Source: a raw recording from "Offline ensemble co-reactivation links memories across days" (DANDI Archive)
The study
The authors image neurons in dorsal CA1 of the mouse hippocampus, with EEG and EMG, while mice explore a neutral chamber, receive weak or strong foot shocks in a different chamber two days later, rest in the home cage and are tested on later days. They ask whether reactivation of groups of neurons after learning links memories formed on different days.

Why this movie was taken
It is one recording of many, an excerpt of a 10 min first exposure to the neutral chamber, before any shock, and was not chosen for what it shows. The adult male wild-type mouse (Ca_EEG3-4; weak shocks later) moves freely under a one-photon head-mounted Miniscope. Neurons express GCaMP6f (virus), brighter when calcium rises. Left: fluorescence, vessels dark. Right: dF/F against each pixel's 25th percentile in the clip, -2.5% (black) to +45.3% (white); brain movement can also outline vessels. The 173 frames cover 57.74 s, about 0.33 s apart, each averaging 10 raw frames, so faster changes are blurred. Pixels binned 2x2; no motion or bleaching correction; scale not recorded. Freezing (immobility scored from video): 38.8-40.2, 45.4-45.9, 53.2-53.8 and 54.2-55.6 s.

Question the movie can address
Which neurons change in brightness during exploration, when and where, and does this vary with the mouse's movement?

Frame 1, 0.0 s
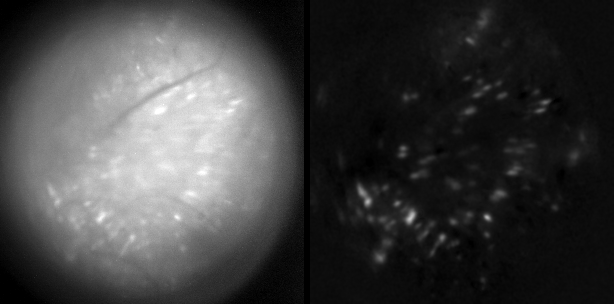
The neurons of dorsal CA1, probably mostly pyramidal cells packed into a thin sheet, are being watched while the mouse explores an unfamiliar chamber. When such a cell fires, especially in a burst, calcium enters through voltage-gated channels and binds GCaMP6f, which brightens within a fraction of a second and fades more slowly. The signal therefore follows recent spiking but cannot resolve single spikes at these frame intervals. In other CA1 recordings, many pyramidal cells fire only in particular places, so movement through space recruits a changing, sparse subset, held in check by local inhibition. This clip tests whether activity shifts as the mouse moves or freezes, before any shock could link this place to fear.

At the start, outside any scored freezing, dozens of scattered cells or small clusters already stand above their own low-activity level. The strongest lie on the far side of the tissue from the large vessel, while much of the centre stays near baseline despite bright raw fluorescence, which there probably reflects resting indicator and out-of-focus tissue. The vessel barely appears in dF/F, so large brain displacement is unlikely, although dark spots beside some bright cells near the vessel's end hint at a slight shift. One frame cannot show whether these signals are rising or decaying.

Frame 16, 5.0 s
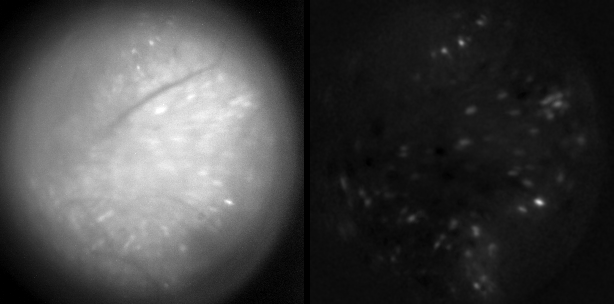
CA1 activity passes from one set of neurons to another within seconds, rather than the whole population rising or falling together. The cells far from the large vessel that were bright at the start mostly fade over about 3-5 s, so they were probably near the end of a firing episode. Meanwhile a tight group beyond the vessel's end builds from about 1 s, peaks near 3.4 s and is fading by 5 s. Several central cells also take brief turns. One neuron near the opposite margin brightens by 3.4 s and stays bright, while a few cells across the vessel join at 4-5 s.

GCaMP6f fades within about a second after a few spikes, but more slowly after strong bursts, and even the quickest fades in this recording take about 0.7-1 s to halve. Signals lasting several seconds therefore suggest long or repeated bursts, or staggered firing among overlapping cells, but a fade of a second or two does not. The large vessel holds its position, so displacement cannot explain these opposing changes, though a slight focus shift may add to the dimming. No freezing is scored here and the mouse moves strongly at about 2-4 s, so successive place-cell firing is plausible, but its position is unknown.

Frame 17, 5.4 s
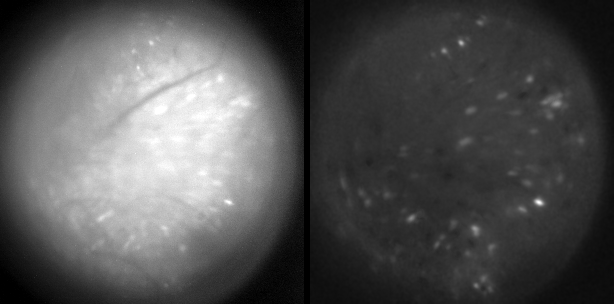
One CA1 neuron just beyond the large vessel's end switches on within about a third of a second, going from barely detectable to clearly bright in both raw fluorescence and dF/F. The abrupt rise fits a fresh burst of spikes loading GCaMP6f with calcium. Its neighbours in the tight group and the bright cell near the opposite margin stay lit with little change, so recruitment is still cell by cell.

The whole field also brightens by a few percent, including tissue between cells and over the vessel. Synchronous input could raise calcium in the dendrites and axons of the neuropil, but so even a rise, reaching the dim margins in one step, more likely reflects a change in illumination or exposure, so it is not evidence of population firing. A central dark spot also largely disappears, which could be a slight tissue shift. The mouse is not scored as freezing, and nothing here ties the new activity to a particular movement.

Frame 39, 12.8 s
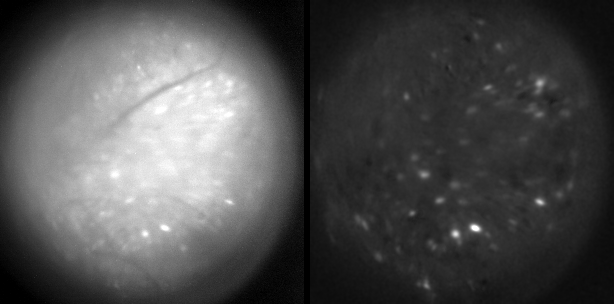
One CA1 neuron on the side far from the large vessel enters a long active episode while the cells around it take shorter turns. It is clearly bright by 6.0 s, reaches the top of the dF/F scale by about 7.4 s and remains very bright at 12.8 s. GCaMP6f decay alone could not hold it there for 5 s, so the cell probably keeps bursting, although clipping may hide fluctuations. The mouse might be lingering in this cell's place field, but its position is unknown.

A row of neurons between this cell and the one near the opposite margin takes a turn at about 6-7.5 s. More cells are lit at 8.4-9.1 s, with another central group at 10.7-11.4 s, then fewer by 12.8 s. A close neighbour brightens weakly at 10.7 s and strongly at 12.4 s, so even adjacent cells are recruited separately. The neuron near the opposite margin dims smoothly until about 12 s and then brightens again, consistent with renewed firing. Activity near the vessel's end also passes between cells, but paired dark and bright spots there suggest slight tissue shift. No freezing is scored, so this turnover accompanies no scored behavioural change.

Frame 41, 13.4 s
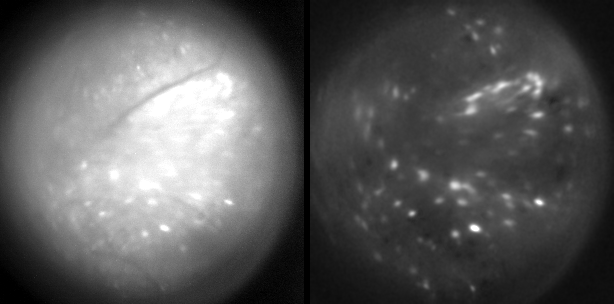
Many CA1 neurons now become active together, a departure from the mostly cell-by-cell turnover so far. Within about 0.6 s, GCaMP6f brightens in two steps, moderately by 13.1 s and strongly by 13.4 s, in a crowded strip along one flank of the large vessel, in a band of cells across the tissue, and in scattered cells near the margins. Shared excitatory input, or a brief release from inhibition, could drive such near-synchronous bursting. CA1 synchrony is best known from sharp-wave ripples, often during pauses, but in mice exploring a novel maze CA1 cells also synchronized while running, locked to theta rather than ripples (PMC12517686). As no freezing is scored and no EEG is shown here, neither can be assigned.

The recruitment is still selective: the long-active cell stays very bright while its close neighbour dims, and much of the centre gains only a diffuse glow. This glow is stronger over the bright tissue than toward the rim, so neuropil or out-of-focus cells probably add to any change in illumination. The vessel and already lit cells nearly hold position, arguing against a sideways shift, though a small focus change could contribute.

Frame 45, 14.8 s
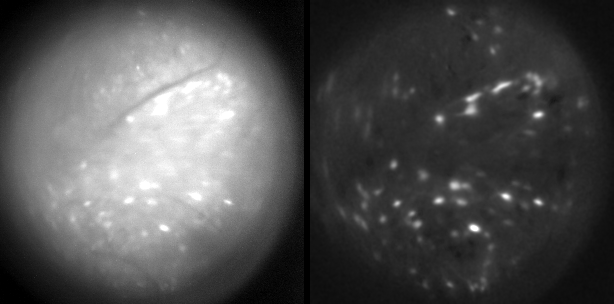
The synchronous episode breaks up into separate firing histories, so the cells recruited around 13 s do not shut off together. The diffuse glow and fainter cells along the vessel flank fade from about 14.1 s, leaving a few discrete neurons bright. This fits the end of a brief shared drive, with GCaMP6f decaying in most cells while some keep bursting. The glow dims as far as the margins, so falling neuropil or out-of-focus signal may be mixed with an illumination change.

New recruitment continues. A neuron at the inner end of the strip is faint at 13.8 s, bright by 14.1 s and stays on. Across the tissue, two cells in the band strengthen while others dim, and another lights up by 14.4 s. The long-active cell persists, now for nearly 9 s. A thin line appearing at 14.4 s near the far margin could be a vessel edge exposed by slight movement, so activity beside it is less certain. No freezing is scored.

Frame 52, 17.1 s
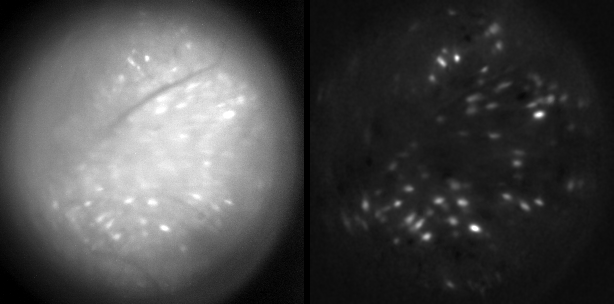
CA1 activity moves to new groups of neurons as the cells recruited around 13 s drop out. The strip along the vessel flank fades steadily over about 2 s, including the neuron at its inner end, which halves in about 1 s and is barely visible by 17.1 s. Fades at this pace are ordinary in this recording, so they could be calcium clearing after a strong burst as easily as bursting that tapers off.

Two new groups take over. A few neurons across the vessel, faint at 15.4 s, are strongly bright by 16.1-16.4 s, while a crowd on the far side, beside the long-active cell, begins brightening around 15.4 s and becomes conspicuous by 16.1 s. Their near-coincident onset despite the distance suggests shared input, but successive place-cell recruitment is also possible. A group near the far margin brightens only briefly, around 15.1-15.4 s.

The long-active cell persists past 11 s. The whole-field dimming at 17.1 s, about 4% in one frame, is abrupt and begins to undo the field-wide brightening of 5.4 s, so it probably reflects illumination rather than a population shutdown. No freezing is scored.

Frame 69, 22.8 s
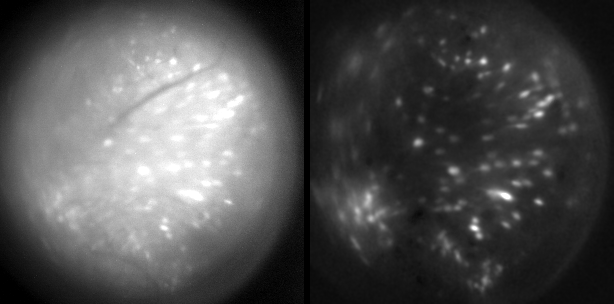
CA1 neurons in many parts of the tissue are recruited almost together at 20.5-20.8 s, in the strongest shared onset so far, while a compact knot flares at the far margin. Nineteen of about 280 detected cells begin rising around 20.5 s, against about four per frame on average, so chance overlap is unlikely and shared excitation or briefly relaxed inhibition is plausible. The whole field brightens only by 1-2%, so illumination cannot explain it, though a slight tissue shift begins at about 20.1 s.

The knot appears at 20.5 s, saturates the dF/F scale at its core at 21.1 s and halves by about 22 s, leaving discrete spots as its glow fades. Nearby cells and their dendrites probably share intense excitation, with out-of-focus light adding haze. This clustering is notable, since two-photon work found no local grouping of place cells by firing location (PMC12933062). The mouse is not scored as freezing and is moving moderately, so such a flare does not need immobility.

Before this, the far-side crowd winds down over about 3 s and an elongated signal builds from 19.1 s. The long-active cell, lit for over 16 s, gains a close neighbour by 18.1 s. By 22.8 s another glowing cluster appears at the outer edge of the faded crowd; part of that rise is field-wide, probably illumination.

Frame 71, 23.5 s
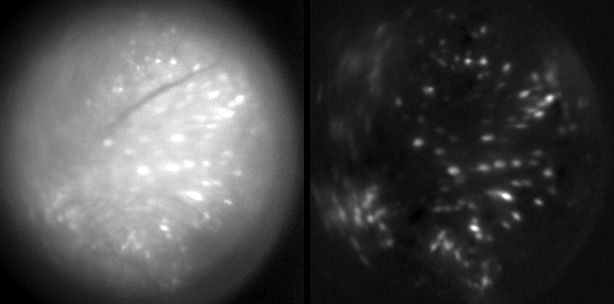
CA1 activity is being trimmed and handed over cell by cell while the field-wide glow of 22.8 s drains away. The glow falls in two steps over 0.7 s, even out to the dim rim, which favours illumination over neuropil for much of that rise. Since this dimming pulls every cell down, the neurons that brighten against it are the best evidence of new firing. A central neuron and one member of the row beside it climb steadily, as does a cell across the vessel, probably through fresh bursts loading GCaMP6f.

In the tight group beyond the vessel's end, one inner neuron fades sharply while its outermost neighbour stays bright, so their firing is separable despite their closeness. The long-active cell persists, but its close neighbour dims. The outer-edge cluster loses haze, leaving separate cells and streaks. Sharper arcs near that margin could reflect slight tissue movement or refocusing, so changes there are less certain. No freezing is scored.

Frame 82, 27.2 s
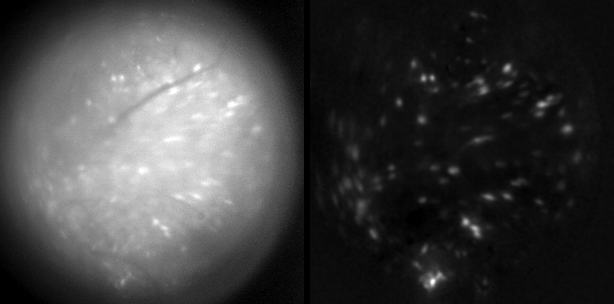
CA1 activity first thins out, then a different set of neurons is recruited almost together. From 23.5 to 25.8 s the central row, the elongated signal and the outer-edge cluster wind down over 1-2 s or more and not in step, so each cell probably stops firing at its own time, its calcium clearing over the next second or two.

Between 25.8 and 26.5 s, a pair of neurons across the large vessel, cells along its flank, one near the opposite margin and a hazy knot at the far margin all brighten. Such distant, near-coincident onsets suggest shared excitation or briefly relaxed inhibition, as at 13 and 20.5 s. Much of the centre is not recruited and the field as a whole rises by only about 1%, so an illumination change cannot explain this. By 27.2 s the haze shrinks while many discrete cells stay lit, consistent with continued bursting or slow calcium clearance.

The long-active cell has now persisted for about 20 s and gains a bright neighbour on its other side by 26.5 s. Focus shift could contribute at the margin. No freezing is scored.

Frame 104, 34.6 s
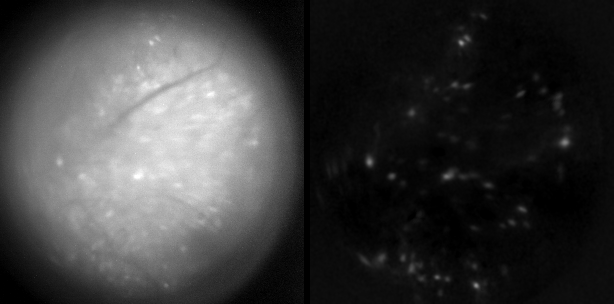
The set of CA1 neurons recruited at 26-27 s disbands, and the active population thins by about 30 s to a level last seen before 13 s. Activity then passes to neighbouring cells and to separate sites. The far-side trio that appears to include the long-active cell is weakening by 28.5 s and almost gone by 32.2 s, ending an episode of over 20 s. The long-active cell takes about 2.6 s to halve, slower than most fades here, so its bursting probably tapers.

A neuron near the margin beyond the vessel's inner end appears by 29.5 s, strengthens to about 33 s and persists, suggesting repeated bursts. Recruitment resumes in two modest steps, at 30.5 s and 32.6 s, each bringing in about a dozen scattered cells. In the central row, a long-lit neuron gives way to an adjoining cell; others join at 32.6-32.9 s, then mostly fade. The far-margin knot becomes scattered cells, and a pair across the vessel lights up from 33.9 s and is bright at 34.6 s. Staggered place-cell firing is plausible, but position is unknown.

The vessel's dark outline in dF/F at 32.2 s indicates slight brain movement, so faint changes then are uncertain. No freezing is scored.

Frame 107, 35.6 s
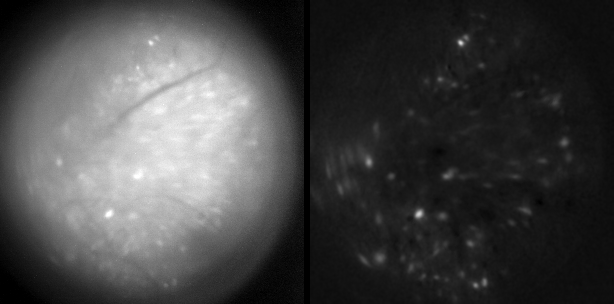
One CA1 neuron between the central row and the far margin starts a strong new episode. At 34.9 s it is barely above its own baseline. It is bright by 35.2 s and brighter still at 35.6 s, in both raw fluorescence and dF/F, which fits bursts that keep loading GCaMP6f with calcium. A dark spot beside it, already there at 34.6 s, indicates slight tissue shift, but its large gain while the vessel holds position favours firing. A weaker neighbour follows, and fainter cells toward the far margin appear mainly at 35.6 s.

The bright pair across the vessel stays active, and one of its members strengthens to 35.6 s while the other does not, so even touching neighbours follow separate firing. A fainter pair close to the vessel fades by 35.2 s, and the central row weakens. The persistent neuron near the margin beyond the vessel's inner end stays lit, while parallel streaks outside it strengthen step by step. These could be cells or processes stretched by optics at the lens edge, or shifted by movement. The faint field-wide rise at 35.6 s is probably partly illumination. No freezing is scored.

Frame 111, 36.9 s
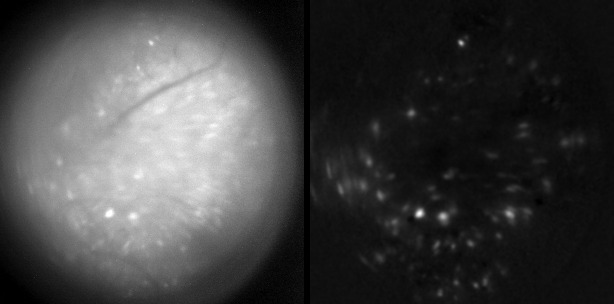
A spreading set of CA1 neurons joins the cell that switched on near 35 s, while several established cells wind down. That first cell stays very bright, and its weaker neighbour climbs from faint at 35.6 s to strongly bright by 36.3 s, peaks at 36.6 s and is slipping by 36.9 s. The stepwise rise, clear in raw fluorescence too, fits successive bursts adding calcium. By 36.3 s another neuron on the same side but well away from this pair brightens and stays on, suggesting partly shared drive, though overlapping place fields could do the same.

Cells between the pair and the far margin take shorter turns, brightening at 35.9 s and weakening by 36.9 s. The central-row neuron and the persistent one beyond the vessel's inner end fade, while a cell at that end emerges at 36.6-36.9 s. The vessel holds position, favouring firing over sideways movement. The field-wide rise at 36.6 s, about 3% and gone one frame later, brings almost no new cells with it and is probably illumination. No freezing is scored.

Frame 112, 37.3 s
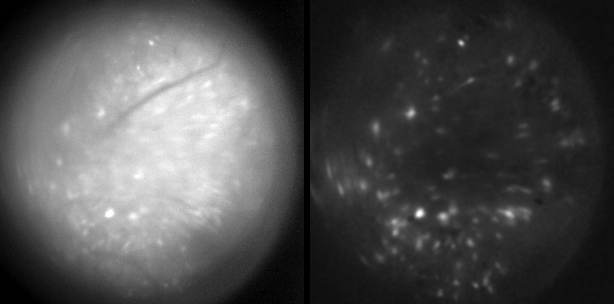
Many CA1 neurons become active together within about a third of a second, resembling the near-synchronous recruitment at 13, 20.5 and 26 s. Most lie between the bright pair and the far margin, where several clustered cells that were faint at 36.9 s now stand out. The other neuron recruited on that side gains bright, elongated neighbours, and the cell at the vessel's inner end strengthens further. Shared excitation or a brief easing of inhibition could make these scattered cells burst at once, loading GCaMP6f with calcium.

The response is selective: the pair's first cell stays very bright, its partner dims slightly, and much of the centre is barely recruited. The whole field also brightens by about 4%, nearly in proportion to its resting level out to the rim. That points to illumination for much of the glow, though shared neuropil activity could add to it, and it cannot explain such uneven gains between cells. A thin streak along the vessel suggests slight brain movement, so weak or elongated signals are less certain. The mouse is not scored as freezing; the first scored bout starts 1.5 s later, too little to infer a link.

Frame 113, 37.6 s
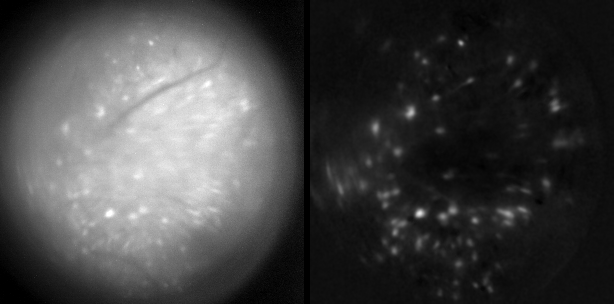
CA1 recruitment continues past the burst at 37.3 s, with a few more neurons joining as the field-wide glow drains away. The glow falls within one frame, out to the dim rim, so illumination probably explained much of the earlier haze. Cells that brighten against this fall are therefore the best evidence of new firing.

A neuron touching the bright pair's partner strengthens while the partner itself dims, and a cell farther along that side goes from faint to distinct. Two more appear near the vessel's inner end, one beside its flank and one toward the centre. Their scattered, near-coincident gains fit fresh bursts loading GCaMP6f, perhaps as late members of the same shared excitation. The pair's first cell and the neuron at the vessel's inner end stay bright, so they probably keep bursting.

The streak along the vessel persists and another lies across it, so slight brain movement makes activity there less certain. No freezing is scored yet.

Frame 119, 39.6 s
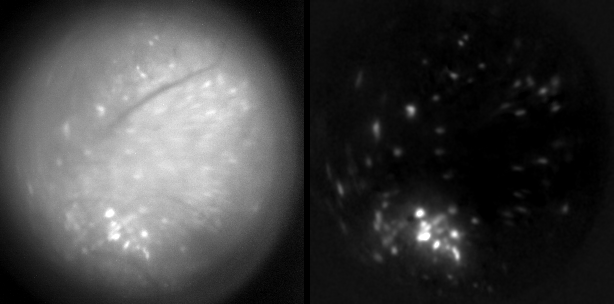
Activity in CA1 becomes concentrated in one compact knot of neurons just as the mouse stops moving, while the scattered set recruited at 37.3 s disbands. Beside the pair's still-bright first cell, toward the far margin, several cells and curved, process-like shapes are faint at 38.6 s, clear by 38.9 s and near the top of the scale by 39.3-39.6 s. This climb over about a second, also strong in raw fluorescence, fits repeated bursts loading GCaMP6f. The surrounding haze is probably active dendrites plus scattered or out-of-focus light.

Meanwhile the partner, its neighbours and most far-margin cells fade, and the centre darkens. Local inhibition could explain this, but falling illumination could too. A few cells across the vessel take new turns.

Freezing is scored from 38.8 s, within a frame of the knot's onset, so which came first is unclear. A pause could favour synchronous firing, but a far-margin knot flared just as sharply at 21.1 s with no freezing scored, so immobility is not required. A local focus shift as posture changes may contribute.

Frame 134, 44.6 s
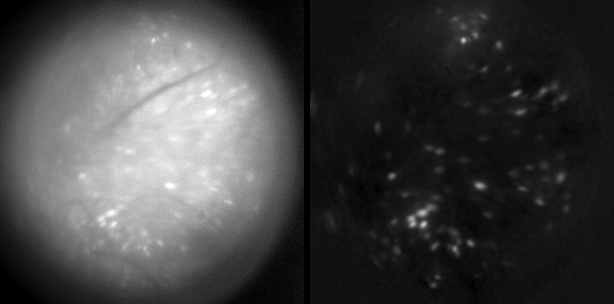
The CA1 knot that lit up as the mouse froze disbands after scored freezing ends, and activity spreads to other groups although the mouse stays fairly still. Freezing ends at 40.2 s, yet one knot neuron is still strengthening at 40.3 s. The haze and many knot cells then fade by 42.3 s. The knot as a whole halves in about 1.7 s, an ordinary pace here, so its cells may simply stop and clear their calcium. The pair's first cell weakens too, after about 7 s.

Recruitment continues elsewhere: a central group beyond the vessel is clear by 41.3 s and then fades, cells along the vessel's flank strengthen around 43 s, and a single central neuron switches on by 43.3-43.6 s and brightens. A cluster across the vessel gathers by 44.6 s. Beside the first cell, close neighbours light up from 42.6 s; one occupies the earlier dark spot, which may therefore have been a quiet neuron rather than tissue shift. The knot begins near a pause but fades while body movement is still low, giving only weak support for a link to freezing.

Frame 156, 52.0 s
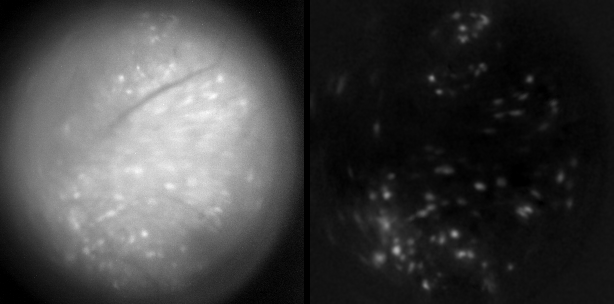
CA1 activity thins to a sparse set, is recruited again across the tissue, then shifts toward the far margin. Beside the old pair, the tight neighbours dim until mainly one cell remains at 48.3 s, while neurons along the vessel flank peak around 46-47 s and then weaken.

At 49.0-49.3 s a row of neurons near the old pair, cells across the vessel and others near the margins brighten together, about 15 detected cells starting within a frame or two, so shared excitation or relaxed inhibition is plausible. This comes as the mouse moves more than at any time since its first freeze. The row follows a faint dark curve, probably a vessel or fold, so slight movement may have sharpened it, but its gain in raw fluorescence supports firing. The central neuron fades and brightens again, as renewed bursting would produce.

By 52.0 s the row is fading, while a hazy knot and several discrete neurons toward the far margin light up. The 45.4-45.9 s freeze is too brief to link to the flank activity. Both later recruitments occur outside scored freezing, the first of them during renewed movement, which weakens a specific tie between clustered activity and immobility.

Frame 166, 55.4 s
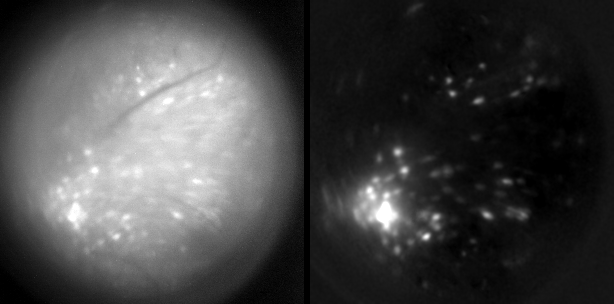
One compact CA1 group discharges far more strongly than anything nearby, late in the second of two pauses. The hazy knot toward the far margin fades by 53.0 s, and a chain of small neurons lights up around the same site by 54.4-54.7 s. Between 54.7 and 55.4 s its core drives GCaMP6f past the top of the scale and becomes very bright in raw fluorescence too. With the vessel steady, this favours intense bursting, perhaps with dendritic calcium spikes, over movement. Clipping and scattered light hide how many cells contribute.

Before this, scattered neurons are recruited nearly together at 52.7-53.0 s, including a cluster between the centre and the far margin that builds until about 53.4-53.7 s. Another on the vessel flank is bright by 54.4 s, while the group at the margin across the vessel fades.

Freezing is scored from 53.2 and again from 54.2 s, so the shared recruitment just precedes immobility while the flare follows it. A compact flare has now accompanied two pauses, but the far-margin knot at 21.1 s flared outside any scored freezing, so pauses are not required and two coincidences could be chance.

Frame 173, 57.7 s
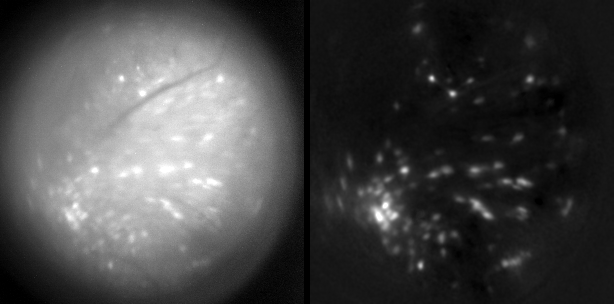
The flaring CA1 group outlasts scored freezing, which ends at 55.6 s, then winds down as activity spreads back across the tissue. The core peaks near 55.7 s, stays saturated until about 56.4 s, is shrinking by 56.7 s, and by 57.1 s has resolved into several separate bright neurons. The flare was therefore probably a cluster of bursting cells merged by clipping and haze, and some still fire.

From 56.1 s, central neurons join in turn. One in the central row brightens first, and by 57.1 s several more form broken rows toward the opposite margin. A single active neuron nearby gains an adjoining elongated signal, probably a neighbour or process. Small cells on the flare's outer side appear from 57.1 s, and two across the vessel strengthen by 57.7 s.

The large vessel holds position and raw fluorescence rises too, favouring firing, although a focus shift as movement resumes could sharpen cells. The spread fits renewed place-cell recruitment, but position is unknown. Across the clip, turnover continues in and out of freezing. Two of the three strongest compact flares fall in or beside pauses and one, at 21.1 s, does not, so the link with immobility stays unproven.

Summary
Dorsal CA1 works here as a sheet of neurons, probably mostly pyramidal cells, whose spiking admits calcium and brightens GCaMP6f. Shared excitation and local inhibition probably set which few fire at once. Over 57.7 s, activity kept passing between sparse sets: cells bright at 0 s mostly faded by 5 s, and the sets at 14.8, 34.6 and 57.7 s differ greatly. Single fades usually halve in 1-2 s, so only longer episodes clearly need continued bursting; one cell stayed bright from about 6 s until 28-30 s.

Against this turnover, scattered neurons brightened nearly together at about 20.5, 26, 37.3, 49 and 53 s, more than shuffled timing would give, and less distinctly at 13 s, then dropped out separately. Compact groups also flared: one at the far margin at 21.1 s while the mouse was not freezing, one as freezing began (39.3-39.6 s) and one from late in a pause until after it (55.4-56.4 s), which resolved into separate neurons by 57.1 s. The tissue shifted by less than one pixel, so most strong, local changes probably reflect firing, although focus shifts and field-wide brightness steps of up to 6% (raised from 5.4 to about 17 s) make faint ones uncertain.

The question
Partly. The movie clearly shows which neurons change and when: different scattered cells brighten at 0, 14.8, 34.6, 37.6 and 57.7 s, along the vessel flank, across the vessel and toward the far margin, while much of the centre is often quiet. It does not establish dependence on movement. More cells are active in bins with less body movement (rank correlation about -0.47 over 30 bins), but this mainly reflects a drift toward more activity and less movement late in the clip: it vanishes for bin-to-bin changes, and about 27 cells are active per frame both during freezing and outside it after 36 s. Shared recruitment occurs in motion (20.5, 26 and 49 s) and just before pauses (37.3 and 53 s). Freezing totals only about 4 s and position is unavailable, so place coding cannot be tested.

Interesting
1. Scattered neurons brighten together five or six times, at irregular gaps of about 4-12 s, so no rhythm is evident. The same analysis gave at most one such episode in each of three other clips from this mouse and none in another mouse. In novel exploration CA1 ensembles synchronize to theta, outside ripples, during running and immobility (PMC12517686), though at about 25 ms, far below this frame interval. I am moderately sure of the co-recruitment, not of its cause. Extract cells after background correction, compare coactivity with shuffled traces, and align it to the EEG.

2. Neighbouring cells flare as compact knots (21.1, 39.6, 55.7 s). They could share inputs or local disinhibition, which would be notable because two-photon work finds no local grouping of CA1 place cells by firing location (PMC12933062). They could also be abnormal: virally expressed indicators can cause confined calcium waves in CA1 (PMC11265795). Those travel slowly and were not tested there with GCaMP6f in CA1, whereas these flares largely stay in place. Similar bright clusters appear in this mouse's home-cage and later test clips, mostly outside scored quiet wake or freezing, so immobility is an unlikely trigger. Two-photon imaging and EEG at flare times could separate these.

3. One neuron stays active for over 20 s while neighbours take turns. It could be lingering in a place field, unusually excitable or an interneuron. The persistence is fairly certain, the cause is not. Position tracking, later sessions and cell-type labels would separate these.

